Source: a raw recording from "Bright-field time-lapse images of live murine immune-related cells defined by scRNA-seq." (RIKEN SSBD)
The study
Single live mouse cells were filmed, then isolated by an automated cell picker and profiled by single-cell RNA sequencing, which gave each cell its type. One set covers three cell lines (T cell, leukemia, hematopoietic progenitor); another covers primary blood CD4+ T, CD8+ T and B cells.

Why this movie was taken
It is one of many recordings pairing a cell's live appearance with its sequencing-defined type, and was not chosen for an event. This cell was assigned to the leukemia line; the three lines were apparently imaged as a mixture (inferred from the file name). Greyscale bright field, one focal plane, 20x objective; brightness is optical contrast and depends on focus, with no fluorescent marker. 30 frames, 1 min apart, 0 to 29 min. The field is a 32 x 32 µm crop, enlarged 4x to 0.08 µm per pixel, with fixed contrast and no averaging. The crop appears re-centred on the cell in each frame (inferred), so travel across the dish cannot be measured and surroundings may shift. Any other cell in view is of unknown type. No treatment, stimulus or control is recorded; medium, temperature and substrate are unknown.

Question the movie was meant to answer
What do the shape, outline and internal texture of this cell look like over 29 min, and do they change?

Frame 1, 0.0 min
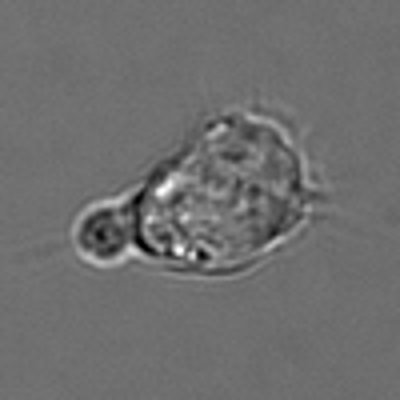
This leukemia cell is a blood-lineage cell growing as a line, and its outline is set by a thin actin-myosin cortex under a flexible membrane. In such cells generally, actin polymerisation pushes out protrusions, myosin contraction pulls in the rear and raises internal pressure, and weak cortex-membrane attachment lets blebs form. The recording asks how far this machinery reshapes an unstimulated cell in 29 min, so that its appearance can be paired with its transcriptome.

The cell is already polarised rather than round: a body about 13 µm across tapers to a neck bearing a rounded knob 4 to 5 µm wide. Continuity of the outline over the neck suggests the knob belongs to the cell, perhaps a uropod-like rear or a large bleb, but a dark boundary separates it from the granular body, so an attached small cell or apoptotic fragment remains possible. A very faint fibre runs outward from the knob's tip, and fine hair-like processes extend from the opposite end; both are probably filopodia or retraction fibres, which would mean some contact with the substrate. Refractile granules, possibly vesicles or lipid droplets, gather toward the neck side, while the nucleus cannot be clearly outlined. The intact edge and textured cytoplasm fit a living cell; one frame cannot show which end leads.

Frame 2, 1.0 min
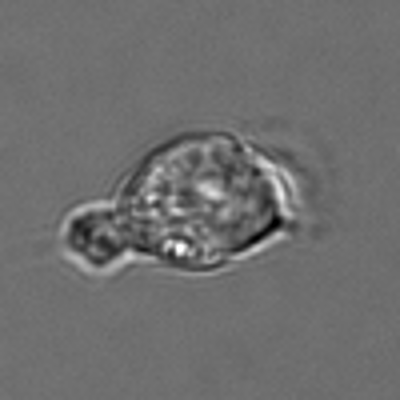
The leukemia cell is actively remodelling its cortex while it moves, and the knob now looks like part of the cell. The dark boundary that separated it from the body has gone, granular cytoplasm runs through a broader neck, and the knob has turned from round to angular. This weakens the attached-cell or fragment reading. A corner is also unlike a bleb inflated by pressure alone, so actin probably now supports the knob's edge.

The body has meanwhile narrowed across its long axis from about 13 to 11 µm, while its length barely changed. Cortical myosin contraction could do this within a minute, perhaps pushing cytoplasm toward the neck, although rolling of the cell would look similar. At the opposite end the separate hair-like processes have given way to a double rim and faint blurred arcs, so they may have retracted, folded into a thin sheet or left the focal plane. The refractile granules have rearranged, with one cluster persisting near the neck. Against the stationary background texture, the cell's centre has moved about 3 µm with the broad end first and the knob has followed by about as much. The broad end therefore leads in this interval.

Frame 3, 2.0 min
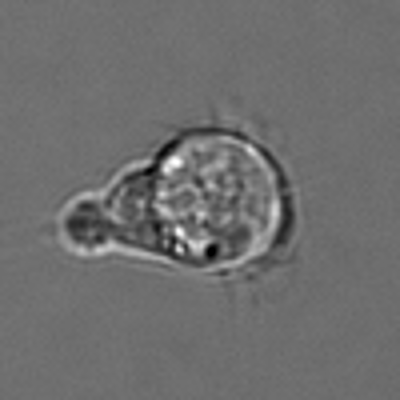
The leukemia cell has sorted itself into a rounded body and a segmented tail, probably through uneven cortical tension. The body has gone from a flattened, cornered dome to a nearly smooth sphere about 11 µm across, as expected if pressure pushes evenly against a taut cortex. A new bulge about 4 µm long sits between body and knob, set off by a sharp cleft on one side. Local actomyosin constriction could pinch there, or cytoplasm could be swelling into a weak part of the cortex; rolling might also expose a bulge already present.

The knob is round again, so its corner was brief and is weak evidence for actin support. Granules now lie mostly along the body-tail boundary, perhaps crowded there by a large nucleus that remains unresolved. The dark spot beside them may be a vesicle or droplet at another focal depth. Faint hairs reappear around the far rim, so the earlier loss was at least partly temporary or focal. Against the stationary background, the cell has now moved about 7.5 µm in 2 min toward the hair-bearing end, and the knob has followed by nearly 8 µm. The knob is thus the trailing end, in the place of the uropod of migrating leukocytes (PMC2808253).

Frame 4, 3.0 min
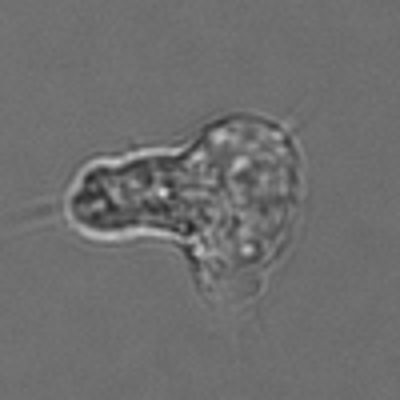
The leukemia cell has probably swapped its taut spherical body for a flatter, spreading front, while the knob, bulge and neck have merged into one thick trunk about 10 µm long and 6 to 7 µm wide. The cleft has gone, and granular cytoplasm runs through the trunk, so the pinch was temporary; cytoplasm probably flowed in as local contraction relaxed. Overall length stays near 19 µm, so material was redistributed rather than the cell simply stretching.

The body now spans about 15 µm across the long axis and extends a faint, granule-poor flap from one side, probably an actin-driven lamellipodium. Its rim has weakened while the trunk's remains strong, which suggests local thinning more than a whole-field focus change, though tilting could contribute. The cell has stopped advancing: against the stationary background its centre has slipped back by about 1 µm, so spreading sideways has replaced forward movement. The faint fibres at the trunk's tip are clearer than at the start. They trail from the end that had been following, which fits retraction fibres holding a rear.

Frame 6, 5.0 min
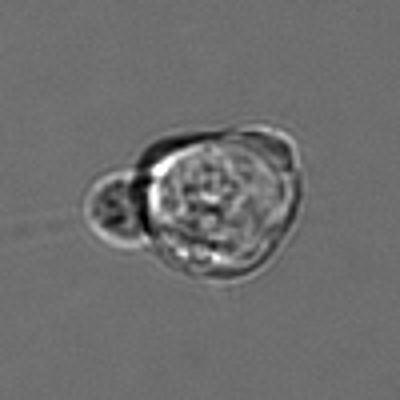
The leukemia cell spread its front further, then pulled it in and rounded up, so its flat and rounded shapes probably alternate as protrusion and contraction trade dominance. At 4.0 min it reached about 22 µm, with thin, irregular ruffles beyond the body, which supports the earlier lamellipodium reading. One minute later those ruffles are gone and the cell is about 17 µm long. Against the stationary background the front edge went out about 5 µm and came back about 4 µm, while the knob stayed within 1 to 2 µm of its place. The cell gained no ground, so the lamella probably gripped too weakly to resist a surge of cortical myosin contraction.

The trunk has been drawn into the body except for a round knob 5 to 6 µm across, again behind a sharp cleft, so this constriction is recurrent. The strong dark crescent and bright inner edge fit a body thickening or lifting off the substrate, although a focal shift may add to them. A smooth, granule-poor cap on the front side could be a bleb or a folded remnant of the lamella. Fine fibres stay attached at the knob's tip throughout, favouring a tethered rear over a loose fragment.

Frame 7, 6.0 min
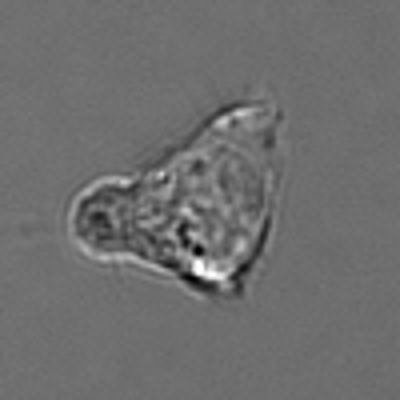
The leukemia cell has spread again within a minute of rounding up, supporting the alternation of protrusion and contraction. Its body is now a fan about 15 µm across, up from 12 to 13 µm, while overall length stays near 17 µm, so the front widened sideways rather than advancing away from the knob. The two pointed corners joined by a fairly straight edge suggest local actin-driven protrusions or adhesion sites with cortex stretched between them. One corner lies where the smooth cap was, which slightly favours a lamella remnant that re-extended over a passive bleb.

The cleft has opened and granular cytoplasm again runs continuously into the knob, so the constriction has relaxed for the second time. The strong crescent has largely gone, as expected if the body flattened, though focus may contribute. A faint oval in the granule-poor front half may be the nucleus, with granules behind and beside it. Faint fibres remain beyond the knob, consistent with a tethered rear.

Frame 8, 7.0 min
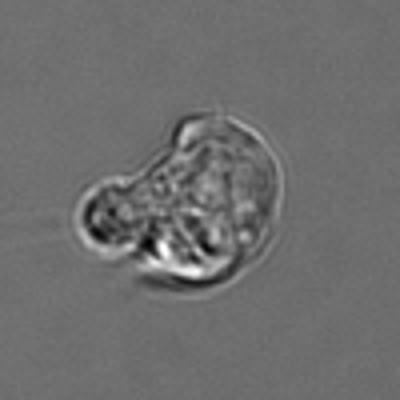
The leukemia cell has probably turned its two-cornered front into one continuous lamella, with actin-driven protrusion filling in between the corners. The straight edge is now a smooth arc with a thin rim and a granule-poor band 3 to 4 µm deep behind it. Both corners have gone within a minute, so they were probably brief protrusions rather than lasting adhesion sites. Overall length stays near 17 µm, so the cell reshaped its front without elongating.

The flanks have swept back toward the rear, leaving a rounded shoulder on one side and a larger lobe overhanging the neck on the other. That lobe's strong dark-bright edge and internal streaks suggest a thickened or folded sheet, though tilt could contribute. A cleft has returned beside the knob, but only on the lobe's side, so the overhang may create it as much as constriction does. Granular cytoplasm still reaches the knob, and faint fibres persist beyond it. The possible nuclear oval is no longer distinct, so the nucleus remains unidentified.

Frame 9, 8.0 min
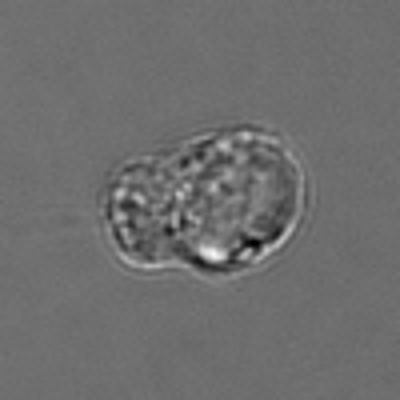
The leukemia cell has pulled in its fan-shaped front and filled out its rear, probably because cortical contraction at the front pushed cytoplasm back through a relaxed neck. Its body narrows from about 15 to 11-12 µm as the shoulder and overhanging lobe disappear, while the knob widens from about 6 to 9 µm and fills with granules. Overall length falls only slightly, to about 16 µm, so the main change is a shift of material between the two ends, although rolling or tilting could exaggerate it.

The side cleft is now a shallow waist with granular cytoplasm across it, as expected if the overhang had helped create it. A compact bright-dark patch remains on that flank, perhaps the last of the folded sheet. The granule-poor zone still lies at the front, so polarity probably survives the contraction. A knob that swells this readily is less like a stable, contracted uropod, and the fibres behind it are now barely detectable, leaving its tethering uncertain.

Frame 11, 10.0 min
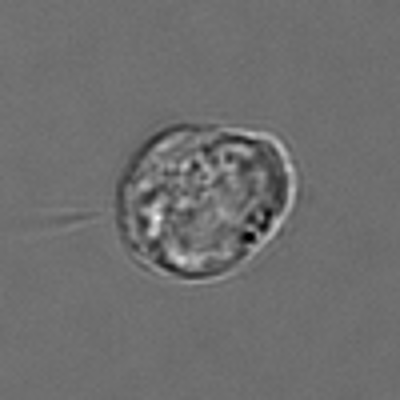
The leukemia cell has drawn its knob fully into the body and become a single compact oval, probably as cortical tension evened out and the neck stayed relaxed. The waist is gone by 9.0 min, and length falls from about 16 to 14 µm while width grows to nearly 13 µm. Complete merging makes an attached cell or fragment very unlikely; the knob was a changeable part of this cell.

As the rear came in, the front briefly pushed out a smooth, granule-poor cap behind a sharp notch, then levelled it to a low shoulder by 10.0 min. Its rounded form and timing suggest a bleb driven by displaced cytoplasm, though a short lamella is possible.

Fibres trail clearly from the rear, at least 8 µm long and running out of view, which restores support for tethering; focus may also affect their visibility. Against the stationary background they lie along the strip where the knob sat during the first minute, as expected of retraction fibres laid down when the cell moved off. The dark patch I called a folded sheet at 8.0 min now resolves into discrete granules along the front flank, more likely vesicles or droplets.

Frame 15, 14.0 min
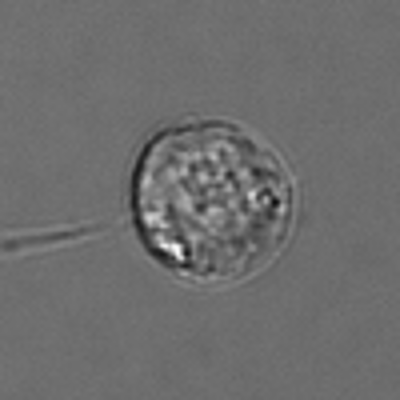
The leukemia cell has settled into a rounded, stationary state, probably because cortical tension has become even while protrusion has fallen quiet. Its front shoulder smooths away after 11.0 min, and the oval becomes nearly circular, about 13 µm across; its centre drifts by less than 2 µm. Unlike the brief rounding at 5.0 min, this one has lasted several minutes without a new lamella. Mitotic rounding is possible, but no chromosomes are visible to support it.

The contents keep moving inside this quieter outline. Dark granules shift along the front flank by 12.0 min, and a bright-dark cluster appears further round on the rear flank at 13.0 min, roughly a quarter turn from where the granules began. If these are the same vesicles or droplets, internal flow or transport fits better than rolling, because the tether's base and a bright patch beside it hardly shift.

The rear fibres now look like one main tether or bundle that keeps its place on the substrate to within about 1 µm. It is wavy from 11.0 to 13.0 min, then straighter, and its contrast rises several-fold between 10.0 and 13.0 min, so it may be thickening or coming into focus. Its faint base at 14.0 min could mean defocus, thinning or detachment.

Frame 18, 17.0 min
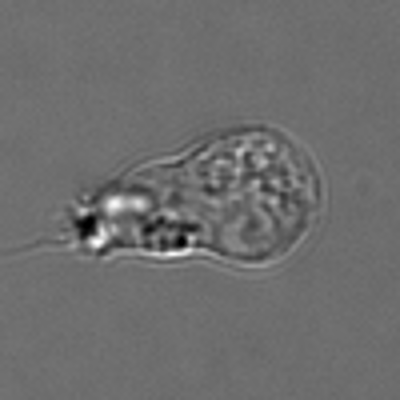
The leukemia cell has ended its rounded phase and begun to move back along its tether, the reverse of its first movement. It stays nearly round at 15.0 min, draws its tether side into a cone by 16.0 min, and by 17.0 min is a pear about 20 µm long with a trunk 6 to 8 µm wide. This speed suggests a drop in even cortical tension, with protrusion, contraction or both then focused along the tether. Against the stationary background the trunk reaches about 8 µm along the tether in 2 min, while the opposite edge pulls in by nearly 3 µm and the cell's centre moves about 3 µm the same way in the last minute. The cell is therefore extending over the strip its rear once vacated, and the trunk may be a new front rather than a tail.

The tether's base is visible again at 15.0 min and splays into several strands at 16.0 min, so the faint base at 14.0 min was probably defocus. Rear-flank granules lie in the trunk, while bright-dark spots at its tip suggest thick or lifted material. Exit from rounding without division argues against mitosis. A smooth oval in the front body could be nucleus or vacuole.

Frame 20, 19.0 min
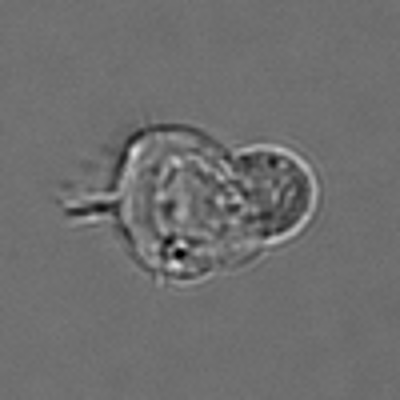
The leukemia cell is now travelling toward its tethered end, so its two ends have exchanged roles. By 18.0 min the trunk tip has opened into a spiky, ruffled skirt about 13 to 15 µm across, probably actin-driven, while the trunk behind it swelled to match the former front. By 19.0 min the skirt has gone and the tether end is a smooth body 12 to 13 µm wide, leaving the old front as a rounded lobe about 8 µm across behind a notch. Against the stationary background the cell's centre moved nearly 12 µm in these 2 min, the old front's edge withdrew by 11 µm, and the smooth body now covers the ground the skirt had occupied. Contraction at the old front probably drove cytoplasm through the neck into the advancing end.

The dark granule cluster stays on the same flank of the tether-side part throughout, so the cell reversed without turning around. The tether end, which trailed at the start, can no longer be called a stable rear. A granule-ringed area 6 to 7 µm wide in the new body may be the nucleus. A short, thick process projects ahead of it; whether this is the old tether or a new protrusion is unclear, since the body has overrun the tether's earlier visible length.

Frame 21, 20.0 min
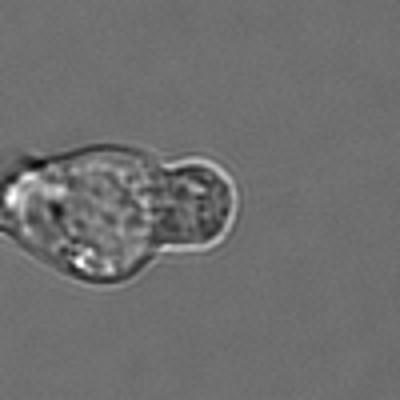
The leukemia cell is pushing quickly onward, with a tapered front ahead and the old front drawn along as a rear lobe. Against the stationary background its visible part moved about 8 µm in this minute, and the lobe's tip moved by the same amount. At least 19 µm of the cell is visible, up from about 16 µm, and the leading tip runs out of view, so the full length is unknown. The broad dome there has become a cone still about 4 µm wide where it leaves the field, with thick, refractile material and a dark flare probably marking a fold or ruffle. A cone that moves on together with the lobe behind it fits an advancing protrusion better than a tail held back by an anchor.

The old front is now a blunt, parallel-sided stub about 7.5 µm wide, with shoulders on both flanks and granular cytoplasm continuous across its base. Its steady advance supports a contractile rear and the role exchange. The refractile granules keep to the same flank, again arguing against the cell turning around, while the granule-ringed nuclear candidate is lost in mottled texture.

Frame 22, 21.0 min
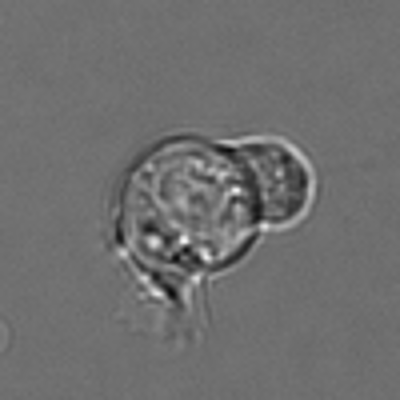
The leukemia cell has rounded its main body without stopping. Against the stationary background its centre moved on by nearly 7 µm in this minute and the lobe followed by as much, so the body has filled the ground the cone occupied rather than springing back from an anchor. Cytoplasm probably flowed into the cone while cortical contraction evened out the outline. The body is now nearly circular and about 11 µm across. A short, tapered skirt with refractile edges and faint fibres projects from it, either a new protrusion or a partly withdrawn one.

The blunt lobe persists at about 7.5 µm wide, but a dark arc now separates it from the body. A tightened neck could do this, as could a thickened body overlapping the lobe.

Skirt and lobe do not lie opposite each other; the axis is bent to roughly 115°. The skirt sits well beyond the tether's earlier visible length and to one side of its line, so it more likely marks a turn of the leading edge than a shifted tether. Granules keep about the same angle from the lobe, which argues against simple rolling. A faint curved line within the body may mark the nucleus.

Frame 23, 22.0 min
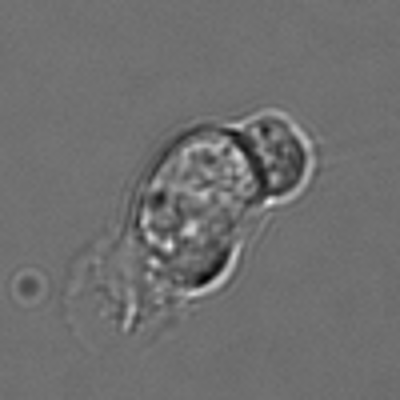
The leukemia cell has turned its tapered skirt into a broad, thin lamella and is steering toward it, probably by renewed actin polymerisation at its leading edge. The sheet is about 9 µm across, granule-poor and wrinkled by one refractile ridge, probably a fold or ruffle. The body has gone from a near circle to an oval about 14 by 9 µm, and overall length rises from about 17 to 24 µm.

The axis has straightened from about 115° to 165°, with the lobe nearly opposite the lamella, as in a leading edge and contractile rear. Against the stationary background the cell's centre moved about 5 µm toward the lamella and the lobe followed by about 3 µm, so the path bends to where the sheet formed. A very faint fibre trails from the lobe, as expected of a rear.

The dark boundary at the lobe persists, favouring a sustained constriction, though overlap remains possible. A smooth bulge with a strong crescent beside the lamella could be a bleb or raised cytoplasm. The possible nuclear line is lost again.

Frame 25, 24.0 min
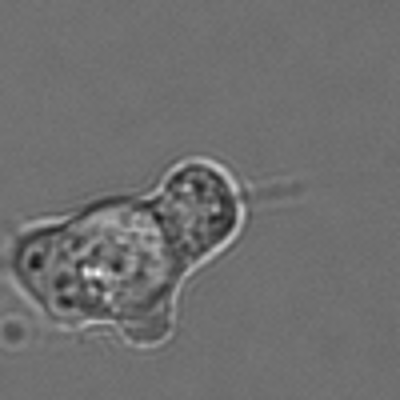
The leukemia cell has crawled on, with the lamella spreading first and the body and rear following. At 23.0 min the sheet fans into a ragged, spiky fringe with projections on both sides, while the body flattens behind it. By 24.0 min the fringe has gone. Granule-rich cytoplasm fills a blunt front where one side had spread, and a smooth, granule-poor bulge about 4 µm wide lies near the other. Probably contraction drove cytoplasm into one protrusion while the other collapsed, though the bulge could be a new bleb.

The nearby particle holds its place against the background texture to within about 0.2 µm, so it is lying still. Measured against it, the cell's centre and the lobe's tip have each moved about 4 to 5 µm in 2 min, slower than at 20.0 min. Faint fibres now trail at least 5 µm behind the lobe, consistent with retraction fibres and further support for the exchange of front and rear. The dark arc across the neck has largely faded, so the constriction relaxed or the overlap ended. Granules appearing dark at the front may partly reflect a height change.

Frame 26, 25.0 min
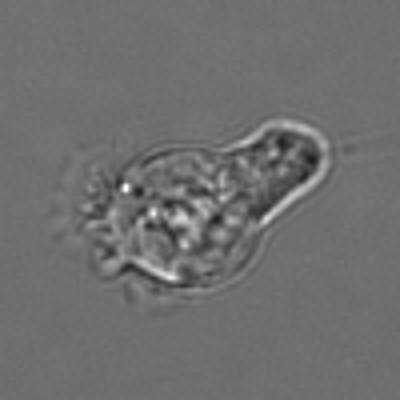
The leukemia cell has advanced about 8 µm in a minute, rounded its body and put out another ragged fringe at the same end, so protrusion at this front is recurring in short bursts. The blunt, granule-filled front of 24.0 min is replaced by a nearly circular body 11 to 12 µm across, edged by a spiky, granule-poor fringe 3 to 5 µm deep. Actin-driven ruffles or spikes would explain the fringe, but retraction fibres left as the blunt front contracted would look similar. The smooth bulge on the flank has gone within a minute, more like a short-lived bleb than a lasting lamella. A strong bright-dark edge beside the fringe suggests the body is thicker or raised there.

The rear lobe has moved up by about 7 µm and become longer and slimmer, about 5 to 6 µm wide, with granular cytoplasm continuous through an open neck, so the constriction has stayed relaxed. Faint fibres still trail from its tip, supporting a tethered rear. The stationary particle can no longer be seen because the cell's flank now covers its place, which fits a cell crawling past it.

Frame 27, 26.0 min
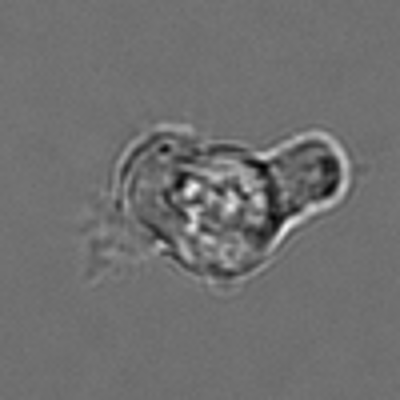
The leukemia cell has probably replaced part of its ragged fringe with a pressure-driven bulge. A smooth, granule-poor cap about 4 µm deep and 7 to 8 µm wide now covers one side of the front, while the fringe beside it has faded to blurred fibres. Its rounded form and appearance within a minute favour a bleb, but the doubled rim could also belong to a lamella folded back over the body. The fading fibres look more like retraction fibres than growing spikes, although defocus may contribute.

The granules have drawn together in the middle and rear of the body, with a dark border excluding them from the cap. A strong dark arc again crosses the neck, so the open neck at 25.0 min was temporary. Renewed contraction there could push fluid cytoplasm forward, though overlap by a thickened body would also darken it. The lobe is slightly shorter and keeps its width near 6 µm. Its trailing fibres have almost vanished, leaving rear tethering uncertain.

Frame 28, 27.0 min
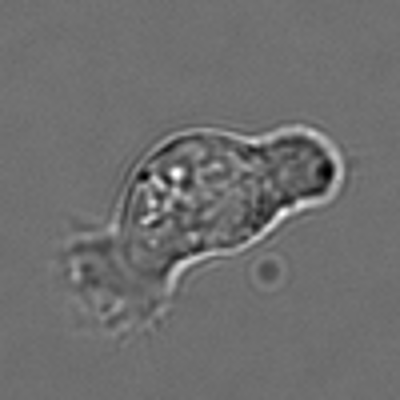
The leukemia cell has spread a new lamella at its front while its body flattens and stretches behind it, probably as actin-driven protrusion regains dominance over cortical contraction. A ragged sheet about 9 µm wide and 5 µm deep, with short spikes along its edge, now occupies the site of the faded fringe. My reading of those fibres as mainly retracting therefore looks incomplete: they marked a site that could protrude again within a minute.

The smooth cap beside it has merged into an even flank, and refractile granules now lie close to that edge. This fits a short-lived bleb filled by granular cytoplasm, although a folded lamella smoothing out remains possible. The dark arc across the neck has broken up and fine granular texture runs into the lobe, so the constriction relaxed or a thickened body stopped overlapping it. The lobe itself stays about 6 µm wide, preserving the front-rear axis. The round, defocused particle has reappeared beside the cell at the same place it held at 24.0 min, so the cell has crawled past it; in the last minute the centre moved about 5 µm and the lobe about 4 µm.

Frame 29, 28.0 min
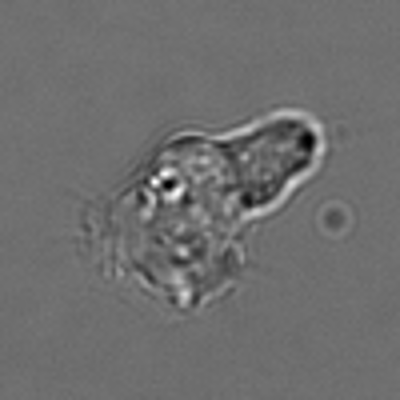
The leukemia cell has flattened its body over its new lamella while its rear lobe stays thick. The nearly smooth body outline of 27.0 min has given way to a weak, broken rim around a mottled sheet about 12 to 14 µm across, while the lobe keeps its strong edge. That contrast points to local thinning, probably spreading against the substrate, more than to a focus change of the whole field.

Overall length drops from about 24 to 18-20 µm. Measured against the stationary particle, the lobe's tip advanced about 7 µm and the front only 2 to 4 µm, as when a gripping front lets contraction pull in the rear. Parallel ridges and faint spikes on one front flank are probably ruffles or folds.

The lobe's base has broadened to about 7 µm, yet a faint dark arc returns there. With no obvious pinch, a thickness step now explains this arc better than constriction. The refractile granules show one dark-centred, bright-ringed body, probably a vesicle or droplet at another height.

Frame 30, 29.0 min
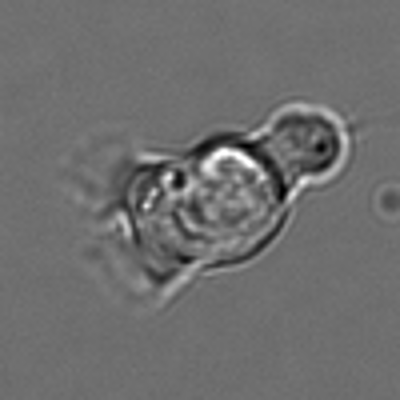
The leukemia cell has gathered its flattened body into a thick mound behind a blunt front and a new faint veil, probably as contraction behind accompanies protrusion ahead. The veil reaches about 5 µm beyond the front, fitting a thin lamella lifted out of focus, although blurred ruffles are possible. Measured against the stationary particle, the rear tip followed by another 2 to 3 µm and the cell's centre by nearly 4 µm.

The rear lobe has shortened into a round knob about 6 µm across, with a visible waist. The strong dark arc now has a bright crescent inside it, supporting a thickness step, but the waist means constriction probably contributes too. A faint fibre trails from the knob, restoring some support for rear tethering. The rounded, mottled region bordered by a curved line may contain the nucleus, still unconfirmed.

Over 29 min the cell repeatedly changed shape and reversed its polarity, so no single outline describes it. Since leaving its rounded state at 16.0 min it has crawled about 62 µm, nearly 5 µm per minute, roughly opposite to its first movement.

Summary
This leukemia cell reshapes itself within minutes, probably through competition between actin-driven protrusion and actomyosin contraction, and it stops and reverses its crawling. The background texture and a small particle stay still, so travel can be measured despite re-centring. From 0 to 2 min the cell moved about 7.5 µm, broad end first, with a granular knob trailing. From 2 to 8 min it gained almost no ground: its front spread and withdrew (spread at 3–4 and 6–7 min, compact at 5 min) while the knob pinched, reopened and swelled. By 9–10 min the knob had merged into the body, showing that it belonged to this cell. The cell then stayed nearly round and in place until 15 min, with moving granules and a fibre lying along the strip its rear had vacated.

At 16–17 min it drew out a trunk along that fibre. By 18–19 min the body had moved into the trunk, and the former front had become the trailing lobe. From 18 min ragged, lamella-like sheets and smooth, bleb-like caps formed at the new front, and from about 21 min faint fibres trailed intermittently from the lobe. From 16 to 29 min the cell crawled about 62 µm, nearly 5 µm per minute with bursts near 8, bending its path at 21–22 min and passing the particle.

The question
The movie answers clearly for outline and partly for internal texture. The cell has no fixed shape: it is knobbed at 0 min, fan-shaped at 6 min, nearly round at 14 min, pear-shaped at 17 min, lobed with a flank bulge at 24 min, and a mound with a knob and faint veil at 29 min. Its edge alternates between smooth and ragged. Its cytoplasm stays granular, with refractile bodies that regroup and change contrast, but one focal plane cannot separate movement from height change. The nucleus is never identified securely. Three other recordings of this line differ: one keeps a knob with a trailing fibre, one goes from lobed to nearly round, and one stays nearly round. This cell's appearance therefore does not stand for the line.

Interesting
First, the cell reversed direction at 16–19 min after several minutes of rounding, and moved back along the fibre its own rear had probably left. Cancer cells on short adhesive stripes also shorten to a nearly round form without a lamellipodium before repolarising the other way (PMC7153896). The reversal is measured; that the fibre guided it is a guess. Its contrast rose before the trunk formed, which may mean thickening or focus. Cutting such fibres, or labelling actin and adhesions during the pause, would test this.

Second, the neck repeatedly tightened and relaxed (2–3, 5–6 and 21–29 min), and at 8 min the knob swelled as the body narrowed. This could mean that contraction pumps cytoplasm between ends, or that the nucleus blocks the neck. I am moderately confident, since overlap and tilt also darken the neck. Three-dimensional imaging with a nuclear dye, with and without myosin inhibition, would separate these.

Third, shape change and travel were uncoupled: the front cycled at 3–8 min without progress, yet similar cycles from 18 min accompanied fast crawling, with lamellae mixed with bleb-like caps (9, 24 and 26 min). Better grip in the second phase might explain this. Confidence in that cause is low. Imaging of adhesion and actin, on surfaces of different stickiness and with Arp2/3 or myosin inhibitors, would test it and distinguish actin-free blebs from folded lamellae.

